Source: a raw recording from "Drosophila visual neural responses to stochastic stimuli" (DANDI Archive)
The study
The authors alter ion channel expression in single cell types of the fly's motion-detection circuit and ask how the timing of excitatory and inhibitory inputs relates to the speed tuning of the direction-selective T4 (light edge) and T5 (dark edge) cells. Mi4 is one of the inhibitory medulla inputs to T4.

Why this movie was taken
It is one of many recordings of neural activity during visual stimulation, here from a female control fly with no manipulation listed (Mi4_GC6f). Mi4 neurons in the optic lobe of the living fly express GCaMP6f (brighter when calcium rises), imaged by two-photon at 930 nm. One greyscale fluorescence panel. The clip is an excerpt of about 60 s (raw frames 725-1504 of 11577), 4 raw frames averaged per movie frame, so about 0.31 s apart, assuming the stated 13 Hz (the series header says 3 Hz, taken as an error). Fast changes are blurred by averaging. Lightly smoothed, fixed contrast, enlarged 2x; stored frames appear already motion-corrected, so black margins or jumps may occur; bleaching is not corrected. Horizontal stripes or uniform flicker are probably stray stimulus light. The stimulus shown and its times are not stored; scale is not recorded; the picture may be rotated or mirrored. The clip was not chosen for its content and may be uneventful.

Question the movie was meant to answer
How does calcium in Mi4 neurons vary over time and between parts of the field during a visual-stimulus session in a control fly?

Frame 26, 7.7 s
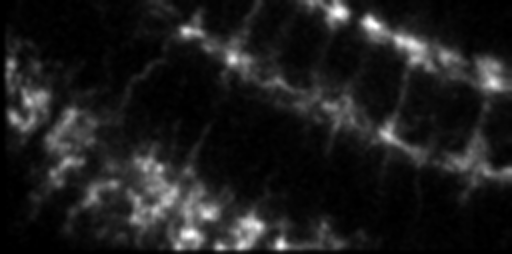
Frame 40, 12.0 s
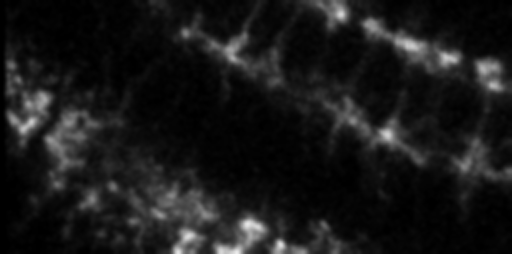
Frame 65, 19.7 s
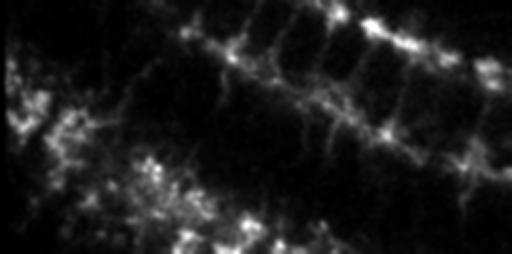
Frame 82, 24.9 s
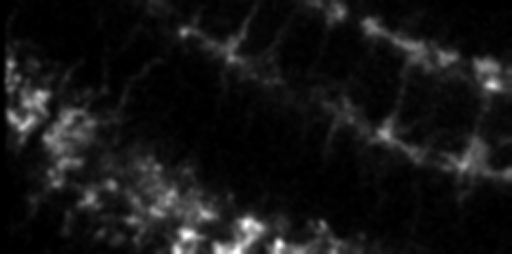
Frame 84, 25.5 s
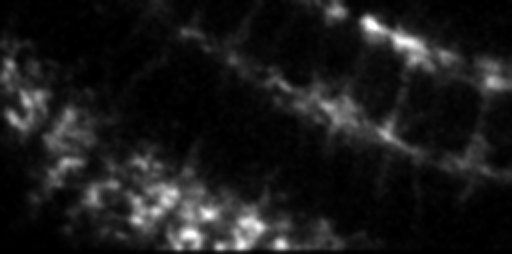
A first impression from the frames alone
The six sweeps and end-column flares form three time-mirrored pairs. Seen: taken in order, the events run sweep-flare, flare-sweep, sweep-flare, flare-sweep, sweep-flare, flare-sweep (end flares near 6.5, 12.9, 27.4, 34.0, 45.4 and 52.0 s). Sweep directions relative to the end branch point are away, toward, toward, away, away, toward. Each consecutive pair is therefore the other played backwards. The approximate delay between cluster flare and end-column flare is about 2.3 and 2.2 s in the first pair, 1.6 and 1.1 s in the second, and 2.2 and 2.0 s in the third, read at 0.31 s resolution. Inference: a bright feature was probably shown along one axis and then its opposite, on at least two axes, so part of the hidden stimulus schedule can be recovered from Mi4 calcium. My summary noted both directions but not this mirror symmetry. A wave generated inside the medulla would not readily give mirrored pairs with matched delays.

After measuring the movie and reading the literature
Fly neurons replay each sweep in reverse
In one fly, three out of three successive pairs of activity sweeps across Mi4 neurons ran in one order and then, about nine seconds later, in the reverse order with matching delays, as expected if something bright on the fly's screen moved one way and then back.

Each Mi4 cell serves one column of the medulla, so a bright edge crossing the visual field should light columns in turn, and an edge moving back should light them in reverse. This minute shows that pattern in 3 of 3 consecutive pairs in one fly. What was on the screen is not stored, so the cause is inferred.

Six sweeps run along the column array, each with a flare of a column group at the upper left. In a true reversal, the midpoint of a structure's two peak times is the same for all structures. It is 31.9-32.5 frames in pair 1 (12 of 12 ROIs), 100.3-100.7 in pair 2 (7 ROIs; four dim ones disagree) and 159.0-159.5 in pair 3 (9 of 9). Timing maps are anticorrelated within pairs (-0.91, -0.81, -0.72), and sweep-free windows never fell below -0.25. End-to-edge delays are 2.2/2.1, 1.1/1.1 and 2.2/2.2 s; end-to-cluster delays differ by 0.7-1.0 frame within pairs.

The finding needs narrowing. Sweep 5 repeats sweep 1 (0.99), so there are two kinds of pair, A-B-A. Focal-plane shifts overlap sweep 3 (frames 81, 83-86), so pair 2 is insecure; pairs 1 and 3 survive interpolation. Without the end group there are only two firing orders, and non-consecutive opposite sweeps mirror each other as well as consecutive ones. The mirror symmetry is therefore a property of opposite directions; the pairing is just the order in which they came.

The second axis rests on the end group changing sides and on l2-to-mid spacing (1.46-1.74 frames in four A sweeps, 0.76-0.83 in two B sweeps). Another spacing separates less well, and a wrapping stimulus on one axis is not excluded. Apparent surround dips did not stand out from random times.

A second control fly shows the reversal in 8 of 8 column bins, although its third sweep mirrors the first too. A cac-RNAi fly shows a weak reversal; three excerpts show no sweeps.

Could processing have made it? Averaging four frames limits timing to 0.31 s and smoothing blurs neighbours, but neither can reverse an order. No frames are duplicated. The 60 s excerpt does limit the count to three pairs, so a general schedule is untested; raw-rate and full-length data were unavailable.

The best explanation is an ROI- or receptive-field-mapping stimulus moved one way and back. The source paper could not be opened. The nearest paper read, PMC13211874, used edges moving in four directions for ROI selection and found non-directional ON responses in other columnar cells. What remains new is partial recovery of an unlogged stimulus: real, but ordinary biology.

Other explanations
1. One axis with a wrapping or periodic bar: explains why, without the end group, only two orders exist and the end-group jump; does not readily explain the changed l2-to-mid spacing. About 17%.
2. Wave generated inside the medulla: about 3%. Midpoints agreeing to about 0.3 frame, a near-exact repeat and recurrence in another fly argue against it; no blank-screen control exists.
3. Motion or focal shifts as the cause: about 3%. Shifts are real and overlap sweep 3; pairs 1 and 3 survive interpolation.
4. Randomly interleaved directions that happen to pair up: three reversals by chance is 1 in 64 if the second direction is drawn freely from four, higher if drawn without replacement. Not excluded as a schedule; it would not change the claim that opposite directions give mirrored timing.

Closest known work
Nearest opened: PMC13211874 (passages read). T4/T5 recordings started with ON and OFF edges moving in four directions for ROI selection; 5-degree bars moved in eight directions; C2/C3 responded to ON edges with no direction preference. Same: opposite-direction sweeps as mapping stimulus, non-directional columnar ON cells. Differs: not Mi4; no mirrored population timing in the passages read.
PMC8891015 (passages read): Mi4 voltage positively correlated with luminance; moving ON/OFF edges shown to T4's columnar inputs. Differs: single-cell voltage, not a population sweep.
PMC10522332 (passages read): similar rig (930 nm, 6-13 Hz, three screens over 270 degrees; light and dark edges used to sort T4/T5 ROIs). Differs: not Mi4 in the passages read.
PMC8371135 (passages read): horizontal and vertical bars map Tm9 receptive fields. Differs: OFF pathway, no reversed pairs.
PMC9474608: could not be opened.
What is left as new: only the recovery of a likely unlogged A-B-A mapping schedule from these public Mi4 recordings.

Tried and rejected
Interpolating focal-shift frames: removes sweep 3's own peaks, so uninformative for pair 2, which stays insecure. Sweep-free windows: positive rho up to 0.93, partly from overlapping windows, never below -0.25; so positive rho alone is weak evidence. Dropping the end group: reversals persist (-0.88, -0.79, -0.69) but consecutive pairs are no longer special. Surround dips at end flares: not reliable against random times. Sliding sweep detector: silent in three other movies but not specific. Whole-field maps in rec_15983310 gave only rho -0.36 to -0.45; column-bin peaks showed the clean mirror.

